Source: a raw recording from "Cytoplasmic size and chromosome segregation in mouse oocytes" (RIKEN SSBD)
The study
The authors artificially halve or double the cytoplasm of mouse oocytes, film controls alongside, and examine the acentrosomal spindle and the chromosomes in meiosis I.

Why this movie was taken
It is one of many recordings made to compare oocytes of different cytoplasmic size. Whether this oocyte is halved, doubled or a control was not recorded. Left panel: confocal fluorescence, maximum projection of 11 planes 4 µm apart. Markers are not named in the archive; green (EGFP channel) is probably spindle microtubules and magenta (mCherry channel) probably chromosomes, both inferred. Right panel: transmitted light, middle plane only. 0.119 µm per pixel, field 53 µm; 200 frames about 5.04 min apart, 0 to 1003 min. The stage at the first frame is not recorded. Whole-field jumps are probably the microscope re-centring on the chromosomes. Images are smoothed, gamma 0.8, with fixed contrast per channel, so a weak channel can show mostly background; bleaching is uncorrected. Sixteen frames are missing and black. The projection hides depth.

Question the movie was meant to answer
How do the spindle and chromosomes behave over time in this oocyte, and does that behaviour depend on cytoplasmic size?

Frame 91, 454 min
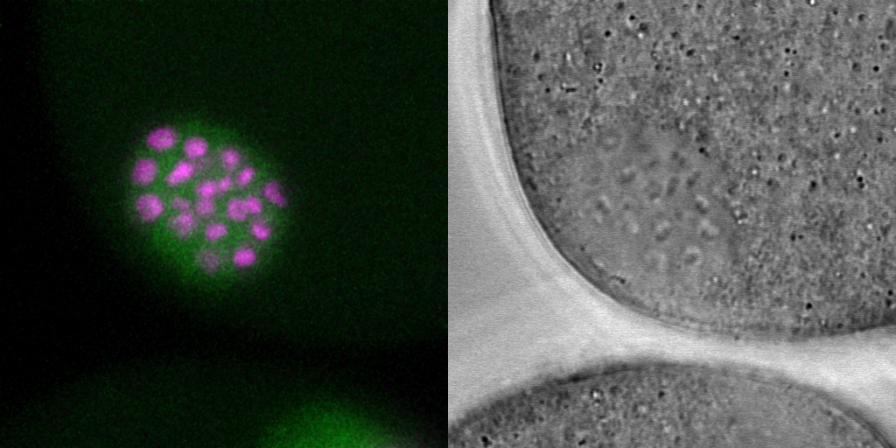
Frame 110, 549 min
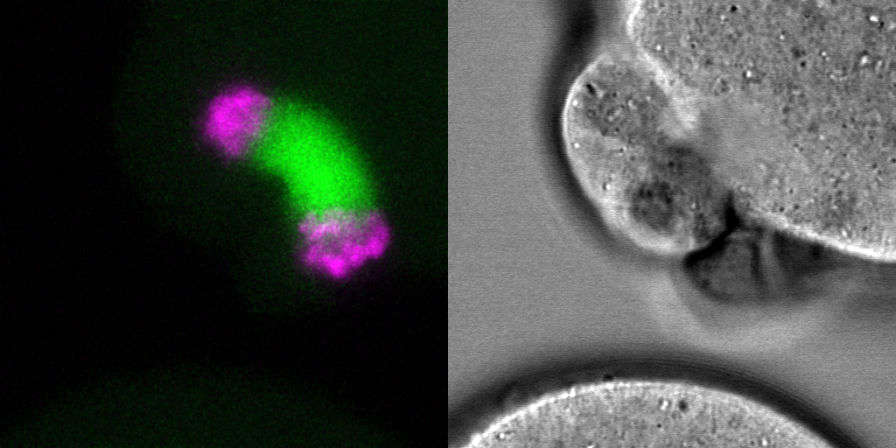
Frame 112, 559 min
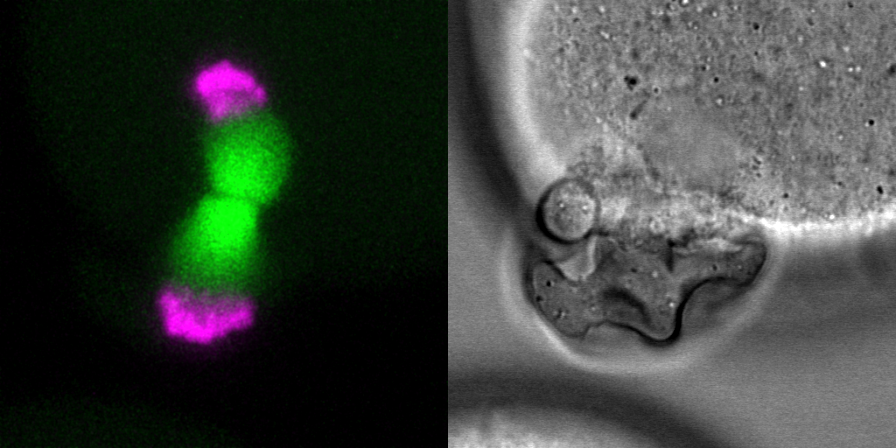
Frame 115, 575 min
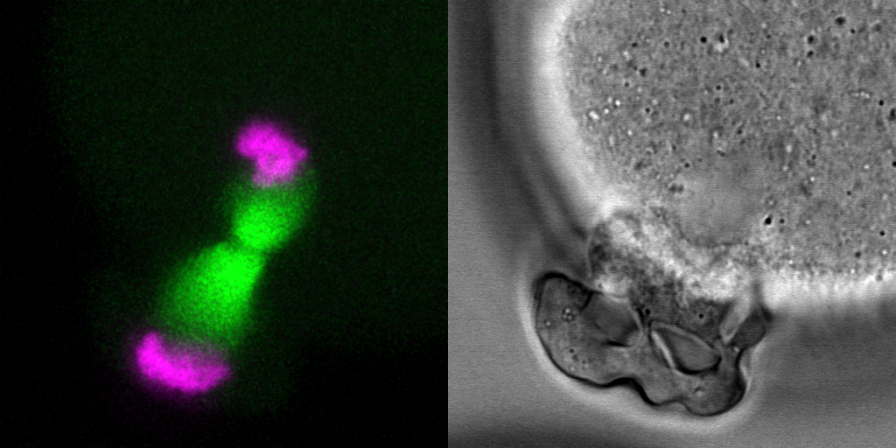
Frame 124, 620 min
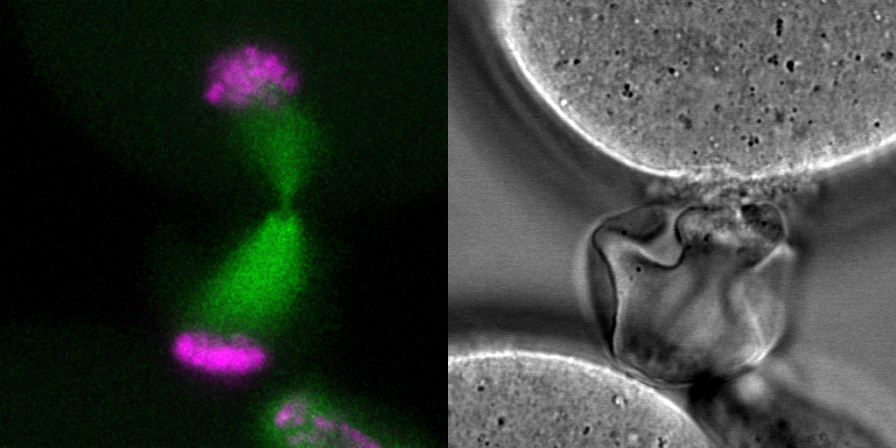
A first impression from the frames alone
Two cortical protrusions compete during meiosis I anaphase, then the spindle swings and only one becomes the polar body. Seen: at 534-549 min the separating chromosome sets lie side by side along the cortex, and the surface carries a large granular lobe near one set and a second, out-of-focus bulge near the other. By 559 min the spindle has swung by about 45 degrees, one set lies over a crumpled outer lobe, and the granular lobe no longer stands out. Established: in meiosis II mouse oocytes a spindle parallel to the cortex raises a protrusion over each set, one collapses and the spindle rotates [PMC8448345]. Inference: meiosis I may use the same symmetry-breaking route when migration leaves the spindle parallel to the surface. This matters because the usual meiosis I picture is a spindle that arrives pole-first. Whole-cell rolling and a focus shift are the main alternatives.

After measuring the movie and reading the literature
Egg's first division starts sideways with two bulges
In two of four mouse eggs filmed, the surface rose in two bulges during the first division; the spindle then swung round, one bulge merged back into the egg and the other became the polar body.

What could not be tested comes first. There is no membrane, actin or myosin marker, no true depth, no perturbation and no record of treatment, so the mechanism is open. Granule tracking to exclude rolling failed.

The mouse oocyte's first division is usually pictured as a spindle that arrives pole-first and pushes one chromosome set into one bulge. In this oocyte the sets separate side by side along the surface, 7.7 and 6.2 um from the projected outline at frame 109. Two frames later they are 20.6 and 4.0 um from it, and the axis turns by about 59 degrees in 15 min. The surface is smooth until anaphase. At 107 it lifts over the whole spindle; from 109 a notch divides the bulge, reaching 5.2 um at 111. The lobe beside the upper set fills with granular cytoplasm, widens and blends into the oocyte; the clearer lobe becomes the polar body. The granular lobe also covers the mid-spindle, so it is not cleanly tied to one set.

Could the imaging have made this? The transmitted view is one plane that shifts twice, so it could hide a lobe, but the fluorescence projection shows the same merging. The projection hides tilt, so part of the swing may be rolling. Rolling alone does not explain a spindle that changes from bent to straight, or a set that ends outside the cell body.

Counts: two lobes with a swing appear in 2 of 4 oocytes, this one and L6. L37 starts with equidistant sets and reorients, but one frame is missing and no second lobe is resolved. L18 has a leading set from the start. L6 differs at the outset: it first looks pole-first, then turns parallel. There the set first carried in the protrusion returns to the oocyte and the other is extruded. That reversal is 1 of 4; in the main oocyte the set slightly nearer the edge was the one extruded.

The same order of events is described for meiosis II (PMC8448345). For meiosis I, PMC6168559 reports protrusion after anaphase onset at a leading pole and cites earlier work suggesting a parallel spindle that rotates, as a point of disagreement. What remains new is two resolved lobes in meiosis I, one merging back, and the single reversal. I call the event real and a new case of a known kind. A shared mechanism, and competition between lobes, are inference. The source paper's full text and the cited 2010 study were not available.

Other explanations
1. Cell rolling. As the whole account about 7%; as a contributor to the swing about 30%, not excluded. Against it as whole account: B lies 4-10 um outside the fitted cell body from 112 to 118, the spindle changes shape from bent to straight, and the notch forms and changes. The direct test, granule matching, failed: correlations 0.25-0.34 with inconsistent shifts.
2. Focus change hides lobe A, about 10%. For: contrast inverts. Against: the green projection, about 40 um deep, shows lobe A merging into the outline. A lobe directly above or below the cell could still be hidden.
3. Lobe A is a bleb or midzone bulge, not a set-associated protrusion, about 30% in the main oocyte. For: it spans mid-spindle, and small blebs occur in L18 and at main frame 112. Against: large, borders set A, and L6 has a lobe at each set in projection.
4. The spindle was pole-first and looks tangential by projection, about 8%. Against: an axis along the radius would also project along the radius, but it projects at 67-90 deg to it at 107-110, on rough fits.
5. Handling of the oocyte: cannot be excluded, because treatment is unrecorded.

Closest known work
Nearest by division: PMC6168559 (opened). Meiosis I mouse oocytes; protrusion first appears after anaphase onset (20 of 20) around the leading pole. It says other findings (its ref 16, Elbaz 2010, not opened) suggest a meiosis I spindle parallel to the cortex that rotates 90 deg after anaphase, and calls opinion contrasting. Same: timing, and rotation as cited. Differs: one protrusion at the leading pole, not two lobes.
Nearest by sequence: PMC8448345 (opened). Meiosis II: a protrusion above each DNA cluster, furrow between, rotation, and collapse of the lobe over the retained set. Same order; differs in division and in having mechanism data.
PMC3179692 (passages): meiosis II cap protrusion and one-sided furrow with rotation. PMC7341875 (passages): meiosis I protrusions and bulges, no two-lobe rotation in what I read. PMC6063951: abstract only, prometaphase bivalent rotation.
LEFT AS NEW: two resolved lobes in meiosis I, one merging back, in 2 of 4 oocytes; and the reversal in 1 of 4 (L6).

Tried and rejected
Granule matching to measure rolling: correlations 0.25-0.34, inconsistent shifts, no positive control, so uninformative. Circle fits: rough; main 106, 110-111 and L6 108-109 are poor. Two-cluster splitting before the sets separate gives meaningless axes, including L6 frames 99-102; in L18 frame 119 it picked up a neighbouring cell. L6 edge distances after frame 110 (20-39 um) are only qualitative because the outline leaves the field. Corrected from my first draft: the L6 notch is not 4.0-4.6 um through 109 but falls to 2.5 there, and projected distances are not true depths. Cytoplasmic size could not be compared, as treatment is unrecorded.

